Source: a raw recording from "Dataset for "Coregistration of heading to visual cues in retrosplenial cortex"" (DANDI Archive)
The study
The authors image calcium activity in posterior dysgranular retrosplenial cortex of awake, head-fixed mice inside a round, air-floated chamber with visual cues on its wall, and ask how this cortex relates the sense of heading to visual landmarks. The collection covers local excitatory neurons or incoming axons, in several mice and rotation conditions; this is one recording, not chosen for its content.

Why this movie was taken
It records local excitatory neurons in female mouse SKKS090 (Slc17a7-Cre, GCaMP6s; brighter when calcium rises with firing) while a motor turns the chamber wall and floor around her. One two-photon fluorescence panel, 1.63 µm per pixel, about 780 µm across. The clip runs 0 to 59.6 s in 150 frames, about 0.4 s apart, each averaging 4 raw frames (timed at 10 frames/s; the file states about 20), which hides fast changes. Heading starts at 342 degrees and increases about 20 degrees/s; full turns end at 17.7, 35.5 and 53.0 s. Cue positions and light times are not given. It is a cropped excerpt of the first rotation block, slightly smoothed, with fixed contrast; sideways motion was corrected, but focus shifts remain. The picture may be rotated or mirrored.

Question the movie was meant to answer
Does the activity of individual neurons vary with heading relative to the chamber and, if so, how consistently across turns?

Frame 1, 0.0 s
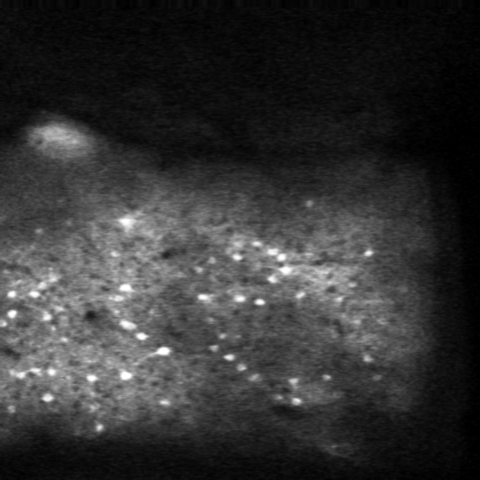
These are excitatory neurons of the posterior dysgranular retrosplenial cortex, where visual input meets the brain's sense of direction. Slc17a7-Cre restricts GCaMP6s to cells using the vesicular glutamate transporter VGLUT1. When such a cell fires, calcium enters through voltage-gated channels and the sensor brightens within a few hundred milliseconds, then fades over a second or more. As the chamber turns around the still mouse, her own vestibular input hardly changes, so a neuron locked to heading must follow cues carried by the chamber, chiefly the visual landmarks. It should brighten at the same heading every 18 s or so; at 20 degrees/s, sensor decay will smear its response across tens of degrees.

At the start, heading 342 degrees, several dozen somata stand out from a dimmer mesh of labelled dendrites and axons, and one sends out a process visible in this plane. Small dark spots in the mesh are probably unlabelled or quiet cell bodies, and the larger gaps vessels in cross-section. The bright cells are scattered, with no obvious grouping by activity. One frame cannot separate recent firing from high resting fluorescence or heavy expression, so which cells are active, and whether any is tuned, must come from their changes across turns.

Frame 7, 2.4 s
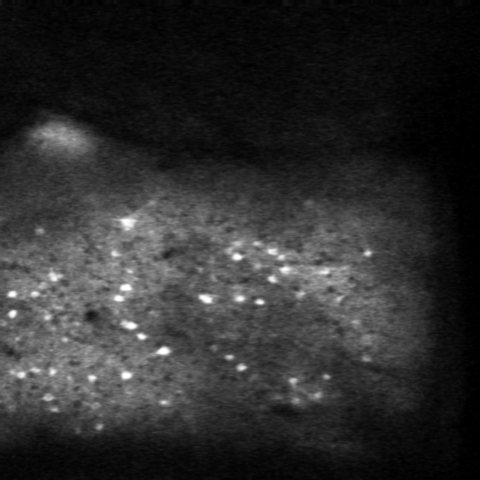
Different neurons rise and fall while most hold steady, so activity is turning over cell by cell rather than across the whole population, as heading passes through zero to about 30 degrees. In a short row of somata, one cell dims gradually over the first second, consistent with sensor decay after earlier firing. Its neighbour brightens by 0.8 s, probably from a new burst of spikes.

At 1.2 s the whole field blurs briefly, most likely because the brain moved in depth, perhaps as the mouse shifted. Several somata look brighter just afterwards, including one beside a steadily bright cell, and stay bright. That persistence fits slow GCaMP6s decay, but a slight change of focal plane could also bring cells in or out. The fainter process on one soma and the new one beside another leave that possibility open.

These changes are candidate responses only; heading tuning requires them to recur about 18 s later.

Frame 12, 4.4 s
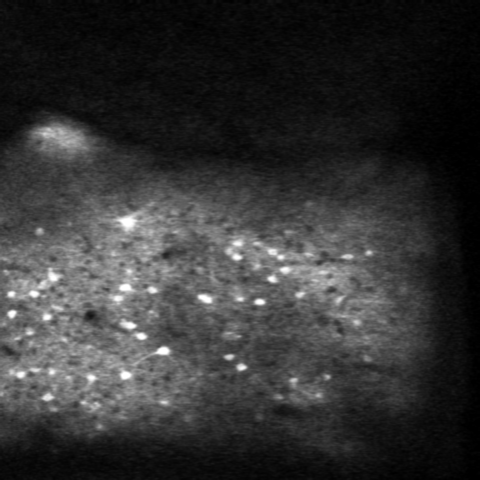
The active set keeps turning over cell by cell as heading goes from about 30 to 70 degrees. One soma below the brightest cell dims steadily to about half its signal by 4.0 s, while its neighbours hold. This slow decline fits calcium being cleared after firing slackened or stopped, with GCaMP6s decay setting the pace. Near the large dark gap, another soma brightens over the same period. A third, beside a steady pair, starts to rise at 3.6 s and is bright at 4.4 s, most likely from a fresh burst.

The plane probably shifted in depth at 4.0 s, when the tissue softens before sharpening. The third soma began to rise before that, which favours firing, though the shift may have added to it. A long, curved process, probably a dendrite, again runs from one bright soma toward another. It is the process visible at the start, so the neuron did not grow it; the shift in plane probably brought it back into view, though calcium entering it could add to its brightness.

The newly bright cells are candidates for tuning near these headings, to be checked from about 20 to 22 s.

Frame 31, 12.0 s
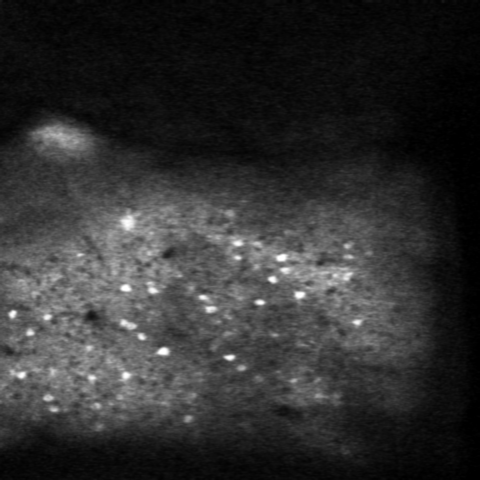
Neurons continue to swap in and out of the active set as heading advances from about 70 to 226 degrees, with no sign of the population firing together. The soma just below the elongated bright cell in mid-field is dim at 8.8 s, bright at 9.2 s and still bright at 12.0 s. Such a steep onset followed by a plateau fits a burst that goes on as sustained spiking. Another, near the steady bright soma, also brightens. Several somata in the cluster toward one edge of the tissue fade by 9.6 s, probably as firing stops and calcium is cleared.

The tissue stays about equally sharp around 9.2 s, so renewed firing is the likelier cause of the new mid-field soma. Small depth changes still occur: the brightest cell's processes thin between 7.2 and 8.0 s, are clear again from 8.4 to 10.8 s, and are lost by 12.0 s. The curved dendrite has gone while its soma stays bright, supporting the view that a plane shift governs whether it is seen.

A cell tuned to roughly 145–175 degrees should fall silent and then brighten again near 26–27 s.

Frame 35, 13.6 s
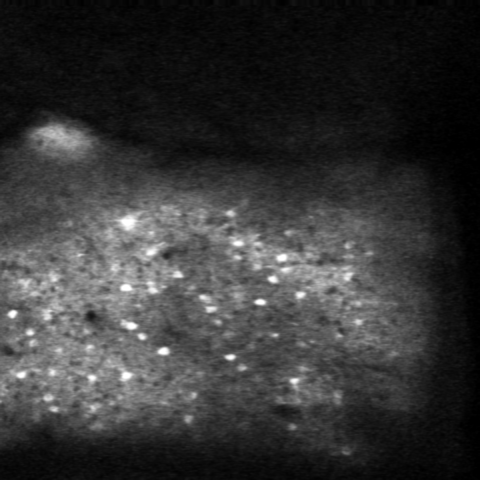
A few more neurons join the active set as heading goes from about 226 to 258 degrees, while most bright somata hold. Next to the upper dark gap, probably a vessel, a soma emerges faintly at 12.8 s and is bright by 13.6 s, with a short streak beside it that may be the base of a dendrite. A second soma nearby, just above the row of steady cells, rises in parallel. Both began before the tissue softened at 13.2 s, so a burst of spikes loading GCaMP6s with calcium is more likely than refocusing alone, though the depth shift may have added to the rise.

The losses are less convincing. Near the edge of the tissue, one compact soma is bright at 12.8 s but diffuse by 13.6 s. That is fast for GCaMP6s decay and coincides with the blur, so the cell probably left the focal plane.

If the two risers are tuned to about 240–260 degrees, they should return near 30.5–31.5 s.

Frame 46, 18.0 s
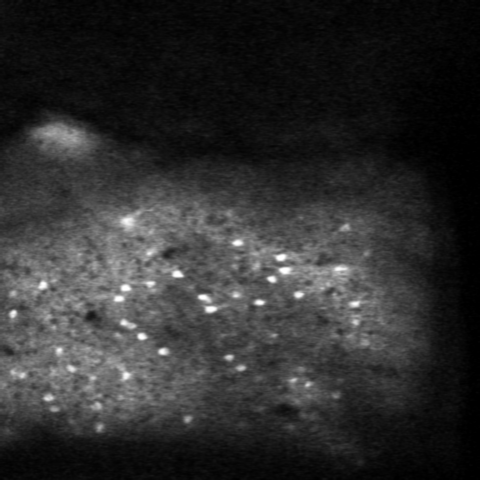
The active set keeps changing as heading goes from about 258 to 348 degrees and the second turn begins at 17.7 s. A soma just below a steady cell in the mid-field row is faint at 15.2 s, bright by 15.6 s and stays bright. Another, toward the tissue edge, emerges at 16.0 s and brightens over the next second. That gradual rise fits continued spiking. The first cell's onset is weaker evidence, because it comes as the tissue recovers from softening at 14.8 s and the brightest cell's process returns at 15.6 s.

That first soma is the one that lit up at 1.6 s and faded after about 5 s. It has therefore returned about 14 s later, at heading near 300 rather than 15 degrees, which argues against a fixed preferred heading.

The elongated bright body dims steadily from 16.0 s, probably as calcium is cleared, and separates into two lobes, so it may be two touching somata. The earlier riser beside the upper vessel dims mainly at the plane shift, so its decline is ambiguous.

Cells appearing here near 300 degrees should return around 33–34 s if tuned. From now on, headings repeat, so earlier candidates can be tested.

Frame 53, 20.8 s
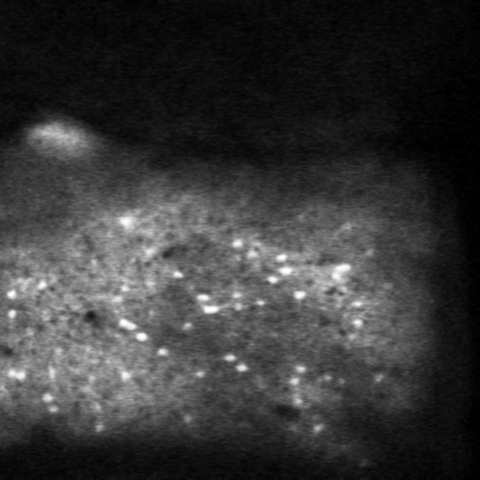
The second turn carries heading from about 348 through zero to 45 degrees, revisiting the range seen at roughly 0.3–3.1 s, and individual neurons again switch independently. Two neighbouring somata in mid-field dim together from 19.2 s and are barely above the surrounding mesh by 20.8 s. The fade takes over a second, much of it while the tissue stays sharp, which fits calcium clearance after firing stops. Meanwhile a soma at the tissue's edge brightens by 19.2 s and persists, and another emerges from the dim mid-field region by 20.0 s, probably as they start spiking. The two-lobed body that dimmed after 16.0 s brightens again by 20.4 s, possibly from renewed firing.

The edge soma was also bright over the first seconds of the clip and dark in between, so its return at similar headings is a possible repeat of a first-turn response.

The pattern of unlabelled gaps starts to change at 20.4 s, so the brain is probably moving to another depth. Somata that appear only then, including those around the lower dark gap, may have been brought into focus.

If heading drives them, the edge cell should return near 37 s and the mid-field cell near 38 s.

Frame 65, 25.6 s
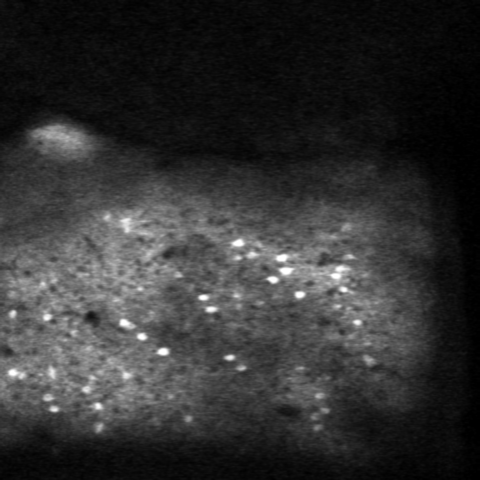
Different neurons keep firing at different times as heading goes from about 45 to 142 degrees. The lowest soma in the diagonal row beside the lower-left vessel gap stays modest until 22.4 s, is bright by 23.2 s, and remains so. Its neighbours hold steady, so it probably fired a burst near 80–95 degrees and kept spiking. In the upper cluster, at least three somata brighten between 22.4 and 24.0 s; one of them has lost about half its signal by 25.6 s, as expected when a burst ends and calcium is cleared, while two last longer. The mid-field cell that emerged by 20.0 s peaks near 22.8 s and is nearly gone by 25.6 s, so its activity spans a limited range of headings so far.

The imaging plane completes a change in depth by about 21.6 s and does not return during this interval. A process on a mid-field soma, different from the curved dendrite seen earlier, goes out of view with it, as do some somata near the lower dark gap. That supports refocusing rather than firing for those cells. The upper-cluster rises come about a second later and are better evidence of activity.

The row cell should brighten again near 41 s if heading drives it.

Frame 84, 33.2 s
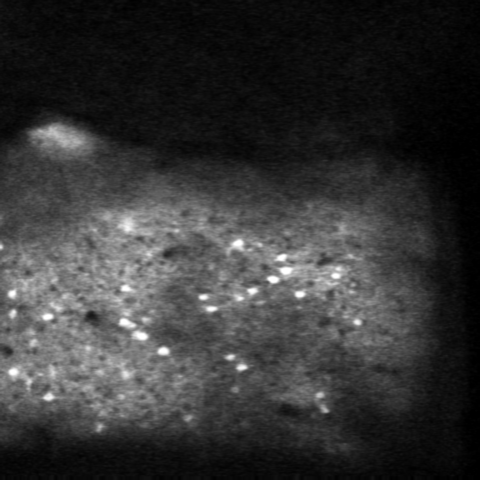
Individual neurons keep handing activity over as heading goes from about 142 to 297 degrees. Two somata, one above the diagonal row and one at the tissue's edge, are faint at 28.0 s but bright by 29.6 s and still bright at 33.2 s, which fits sustained spiking from roughly 200–225 degrees. The edge soma was last active near 20 s, at headings around 10–100 degrees, so this return at a very different heading weakens the case that it is tuned. In the lower pair, the dim neuron rises past its partner, so even neighbours change independently. Several somata near the lower tissue border fade, probably as calcium is cleared.

A mid-field soma close to the steady row emerges by 28.8 s and strengthens to 33.2 s. It is not the 16.0 s candidate, whose site stays dim throughout, so no return of that cell is seen near 300 degrees.

The middle cell of the diagonal row broadens at 32.0 s, perhaps because a touching neighbour fires. The lowest cell has stayed bright for over 200 degrees, weakening the earlier idea of tuning near 80–95 degrees.

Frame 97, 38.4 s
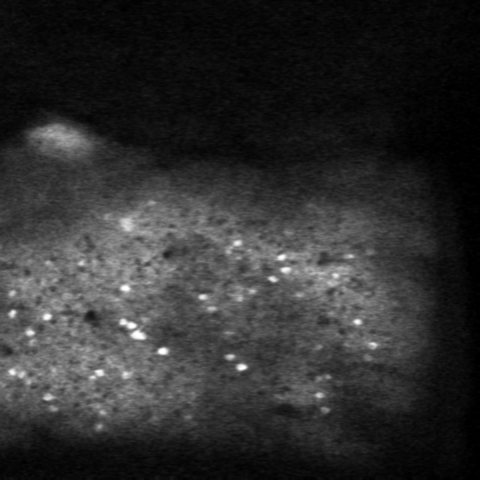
Activity passes to new neurons as heading goes from about 297 degrees through zero to 44, completing the second turn at 35.5 s. In the lower cluster, a soma emerges faintly at 36.0 s, is clear by 36.8 s and persists. Another, nearer the small dark vessel gap, climbs more slowly from 34.0 s to 38.4 s, as expected if spiking continues and calcium builds up.

A soma at the far tissue margin is prominent by 36.8 s and stays so. Its site was dark at 19–21 s, so it is not the edge cell whose return was forecast for 37 s. That edge cell was already bright from about 29 s and is slowly fading now, so it gives no separate response at the forecast heading. The predicted mid-field cell shows no return by 38.4 s. Several somata in the steady mid-field row fade from 36.0 s, probably through calcium clearance, although a slight plane change may contribute: a fine process appears beside the diagonal row at 36.8 s.

That row's upper body now resolves into two lobes, supporting touching somata. The lowest cell has stayed bright for roughly 300 degrees, so a return near 41 s can no longer test tuning.

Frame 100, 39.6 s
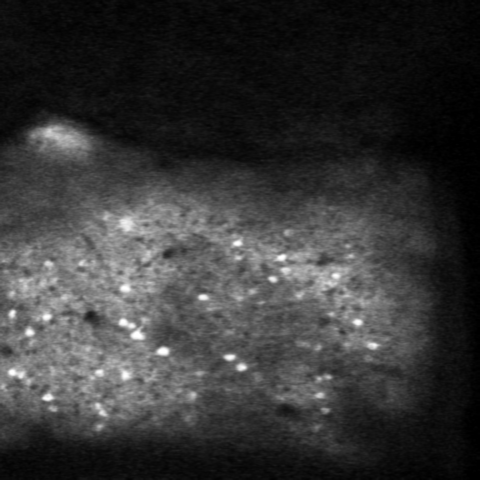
Individual neurons continue to change independently as heading goes from about 44 to 68 degrees.

The brightest cell in the diagonal row regains its process, probably a dendrite, at 38.8 s, while a dark streak, perhaps a vessel, appears in the upper tissue. Both point to a small shift in depth. The process then persists, so later changes are somewhat easier to attribute to firing, despite softening at 39.2 s. One soma below a steady mid-field cell fades stepwise until it is almost gone by 39.6 s, after staying bright since 9.2 s, through more than a full turn. It probably stopped firing and is clearing calcium, since close neighbours hold. The middle cell of the upper row dims too after 38.8 s.

Near the lower border, a soma beside another has been climbing since about 36 s, is clear by 38.8 s and still rising at 39.6 s. Its slow start, well before the process returned, fits continued spiking better than refocusing. It was dark when these headings came round on the first two turns. If heading drives it, it should return near 55–57 s.

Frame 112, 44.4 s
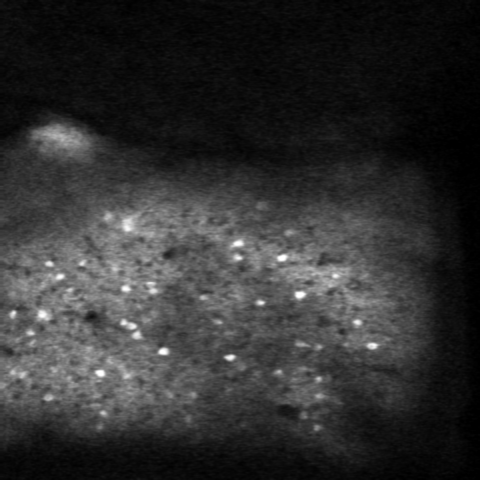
Individual neurons keep switching independently as heading goes from about 68 to 165 degrees. Beside a steady soma in the upper cluster, another emerges at 40.4 s and is clear by 41.2 s, before any obvious focus change, so it probably fired a burst near 80–100 degrees. It occupies the place of the soma that lit up at 3.6–4.4 s on the first turn, at about 55–70 degrees. Its site stayed dim at these headings on the second turn, so heading alone does not account for it. A mid-field soma rises by 42.0 s, is strong by 42.8 s and persists.

Neighbours diverge too. In the lower pair, one cell fades almost completely while its partner holds. Such local contrasts favour separate calcium clearance and spiking over a shift of the whole plane. The process-bearing cell in the diagonal row dims steadily after 41.2 s; the lowest cell stays bright throughout and so shows no separate response near 41 s.

Across many cells, the set now lit resembles the set lit about 33 s earlier more than the set one turn earlier. The unlabelled gaps look different at those two times, so a matching focal plane is unlikely to explain it.

At 43.6 s the upper-cluster riser splits into two bodies, so depth may contribute there. If heading drives it, it should return near 58 s.

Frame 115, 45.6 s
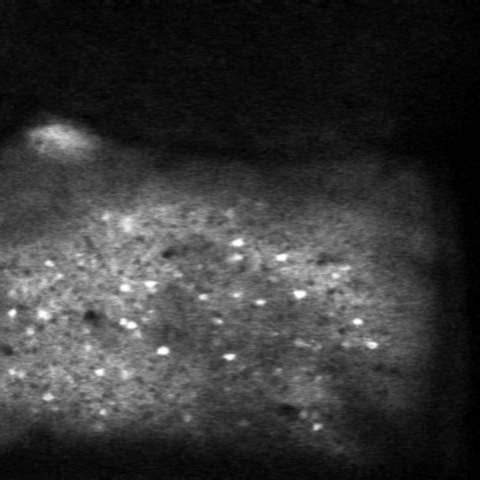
Only a few neurons change convincingly as heading goes from about 163 to 187 degrees, because another probable depth shift intervenes. A mid-field soma strengthens gradually from 44.4 s, before and through the softening at 45.2 s, so it is probably still spiking. In the upper-left group, one soma fades over successive frames until almost lost by 45.6 s. That fits calcium clearance, which the shift may have hastened.

The upper-cluster riser that split at 43.6 s loses its lower body after 45.2 s while its upper neighbour abruptly brightens. They are probably two neurons lying at slightly different depths, so a return near 58 s must be matched to the right one. Two somata in the lower cluster also vanish, and another mid-field cell appears, only as the tissue resharpens, so refocusing could explain them.

No change here can be confidently matched to a response at these headings on earlier turns, so tuning remains unproven.

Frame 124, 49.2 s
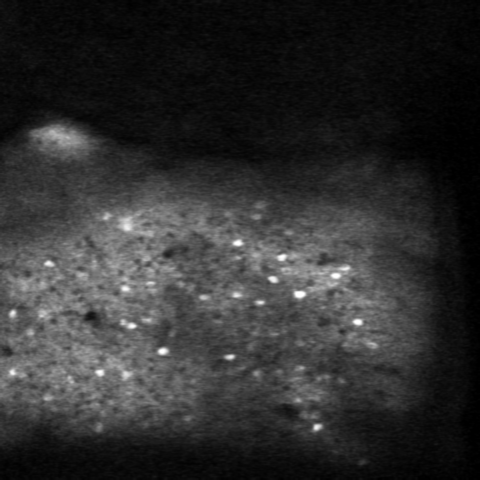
Several neurons join or leave the active set as heading goes from about 191 to 265 degrees. A soma to the left of the upper-left pair appears at 46.8 s, peaks around 47.2 s and fades by 49.2 s, probably from a short burst followed by calcium clearance. One member of that pair dims to near background while its partner remains visible, and a soma left of the dark vessel gap also fades. The tissue shifts at 47.2 s and by 48.0 s has settled, though not at quite the same depth as before, so some of these losses may owe something to focus.

Beside the upper-right gap, a soma flanked by a short streak is bright by 46.4 s and stays so. It is not either of the first-turn risers at 240–260 degrees, which lay near a different gap some 300 µm away. Above the mid-field row, a faint soma is present by 48.0 s at the site of one of those two risers, but it is much weaker than on the first turn and appeared before the forecast heading. The other riser stays dark. Neither responded when these headings came round on the second turn, near 30–31 s, so consistent tuning is not supported.

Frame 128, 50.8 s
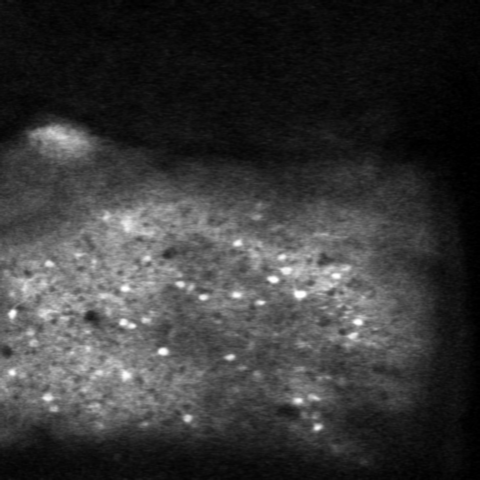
The strongest evidence for changing activity comes before 50.4 s, as heading goes from about 265 to 297 degrees. In the lower cluster, two neighbouring somata brighten by 50.0 s and stay bright, probably as spiking admits calcium. Beside the upper-left dark gap, a soma emerges faintly at 49.6 s and persists. A soma above the mid-field row dims from 49.6 s, as expected if it stopped firing and is clearing calcium.

The abrupt events are weaker evidence. The tissue softens at 50.4 s, and by 50.8 s several scattered somata appear together, including two near the lower border. A shift in depth probably exposed many of them, although some may also be firing.

One newcomer lies just below a mid-field cell, but it is not the 16.0 s candidate near 307 degrees: that neuron's own site remains dark. On two later passes through this heading, near 33 s and now, it has not responded. Its brightening at 16.0 s was therefore not a repeatable heading response here.

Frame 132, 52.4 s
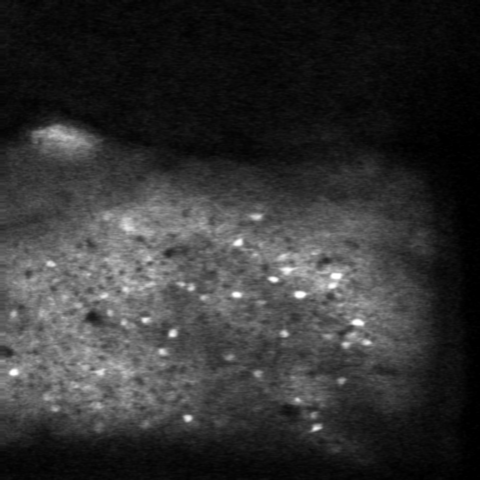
Much of this turnover probably reflects the brain settling to another depth, with a few neurons changing their firing as heading goes from about 297 to 330 degrees. At 51.6 s, unlabelled gaps in the mesh change and stay changed, and several somata that had appeared by 50.8 s, including those near the lower border, abruptly weaken. This supports the earlier view that a plane shift had exposed them.

A mid-field soma emerges at 51.6 s and strengthens through 52.4 s, while the lowest bright cell of the diagonal row loses about a third of its signal over the same frames. Another soma in the dim mid-field region also switches on at 51.6 s. Spiking in some and calcium clearance in others would explain the contrast. Yet all three changes begin with the change of plane, and the fading cell had been steadily bright for half a minute, so cells entering and leaving focus explain the pattern at least as well. A pair beside the central vessel gap and several row cells also fade progressively.

Neither riser had a first- or second-turn response, so heading tuning remains unproven.

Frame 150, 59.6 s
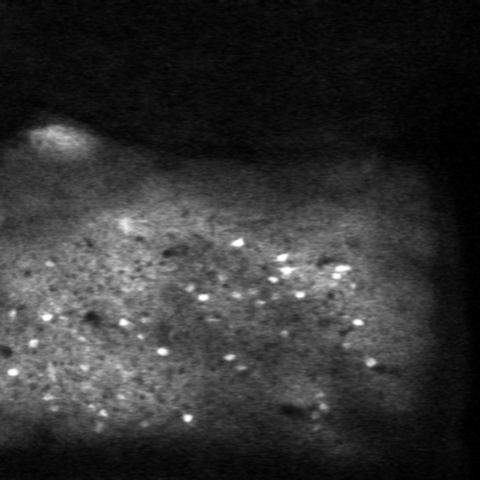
The active set keeps turning over cell by cell as heading goes from about 330 degrees through zero to 116, completing the third turn at 53.0 s. In the mid-field row, one soma dims mainly after 56.0 s, while a neighbour strengthens from 56.0 s to become bright. Calcium clearance in one and spiking in the other fit better than a uniform depth shift. Further down, one of two close somata is bright by 57.2 s and persists as its partner weakens.

The best single recurrence is a lower-border soma that starts to brighten at 54.8 s and stays bright from 55.2 s, at about 20 degrees and beyond. It rose slowly near similar headings one turn earlier, yet was dark there on the first two turns. The upper-cluster soma that lit up near 41 s stays dark at 57–59.6 s. Another soma toward the far end of that cluster flickers, bright at 57.2 s, dim by 58.8 s and bright again at 59.2 s, but it lies some 300 µm away and is a different neuron.

The lit set resembles the one seen about 31 s earlier more than those one, two or three turns earlier. The plane partly resembles the earlier one here, which may contribute, and a process above one mid-field soma shows only at 53.6 and 54.8 s, so depth is still unsettled. The clip does not establish heading tuning.

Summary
Excitatory retrosplenial neurons combine visual and directional signals, and GCaMP6s reports their firing as calcium enters with spikes and is then cleared. Throughout the clip, the active set turned over cell by cell across about three and a third turns, with no sign of the whole population firing together. Some somata rose gradually, as expected of continued spiking (12.8 to 13.6 s, 36 to 40 s). Others faded over a second or more, probably after firing slackened or stopped (2.4 to 4.0 s, 19.2 to 20.8 s, 36 to 40 s). Typical bright spells lasted about 4 to 10 s. A small minority stayed bright almost throughout, including two cells in the diagonal row.

Depth shifts repeatedly interrupted this. Some were brief softenings (1.2, 4.0, 13.2, 14.8, 45.2, 50.4 s). Others left the plane changed for many seconds, around 21, 46–48 and 51.6 s. Somata that switch on or off at those moments are weak evidence of firing. Gradual changes, or opposite changes in neighbours within a steady plane, are stronger.

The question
Activity clearly varies during rotation, but it does not repeat from turn to turn in this minute. Across cells, responses on successive turns were no more alike than chance, and the lit set one turn (17.7 s) later tended to be a different one. Single candidates agree. The neuron bright at 16.0 s, near 307 degrees, stayed dark at that heading on the next two passes. An upper-cluster neuron lit at about 4 and 41 s, near 55–100 degrees, but not at those headings on the second or fourth pass. A lower-border neuron rose at similar headings near 38 and 55 s but was dark on the first two turns. The 240–260-degree match suggested at 49.2 s involved mostly different cells.

What recurs instead is slower. Neurons tended to come back in the same order after about 32 s (34 s early, 30 s late), roughly 1.8 turns and distinct from two full turns (35 s). This holds between 2–14 and 33–45 s, whose focal planes differ. It is weaker evidence between 22–30 and 52–60 s, whose planes partly match. Slow depth drift cannot be fully separated, and the clip holds fewer than two cycles, so it remains provisional.

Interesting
1. Some neurons stay bright at every heading. They may fire tonically, rest at high calcium or express too much sensor. The persistence is clear, its cause is not. Cell-attached recording, or a sensor-independent red reporter, could separate these.

2. Close neighbours change in opposite directions, as in the lower pair at 33.2 and 44.4 s. This suggests that nearby cells receive different inputs or differ in excitability, with activity intermixed locally. I am moderately confident of the contrast, though cells at slightly different depths could mimic it. Volumetric imaging, with correlations plotted against distance, would test this.

3. The roughly 32 s sequence could be an internal heading that turns at about half the chamber's speed, since a still head gives no vestibular turning signal. This is a guess. In passively rotated, restrained rats, head-direction cells do underestimate rotation, but by only a few degrees per second at 180 degrees/s (PMC9770022). Arousal, darkness or depth drift could also set the pace. Longer blocks at several rotation speeds, known light times, pupil tracking and a static red marker would distinguish these: an internal heading should speed up with the chamber, drift should not.

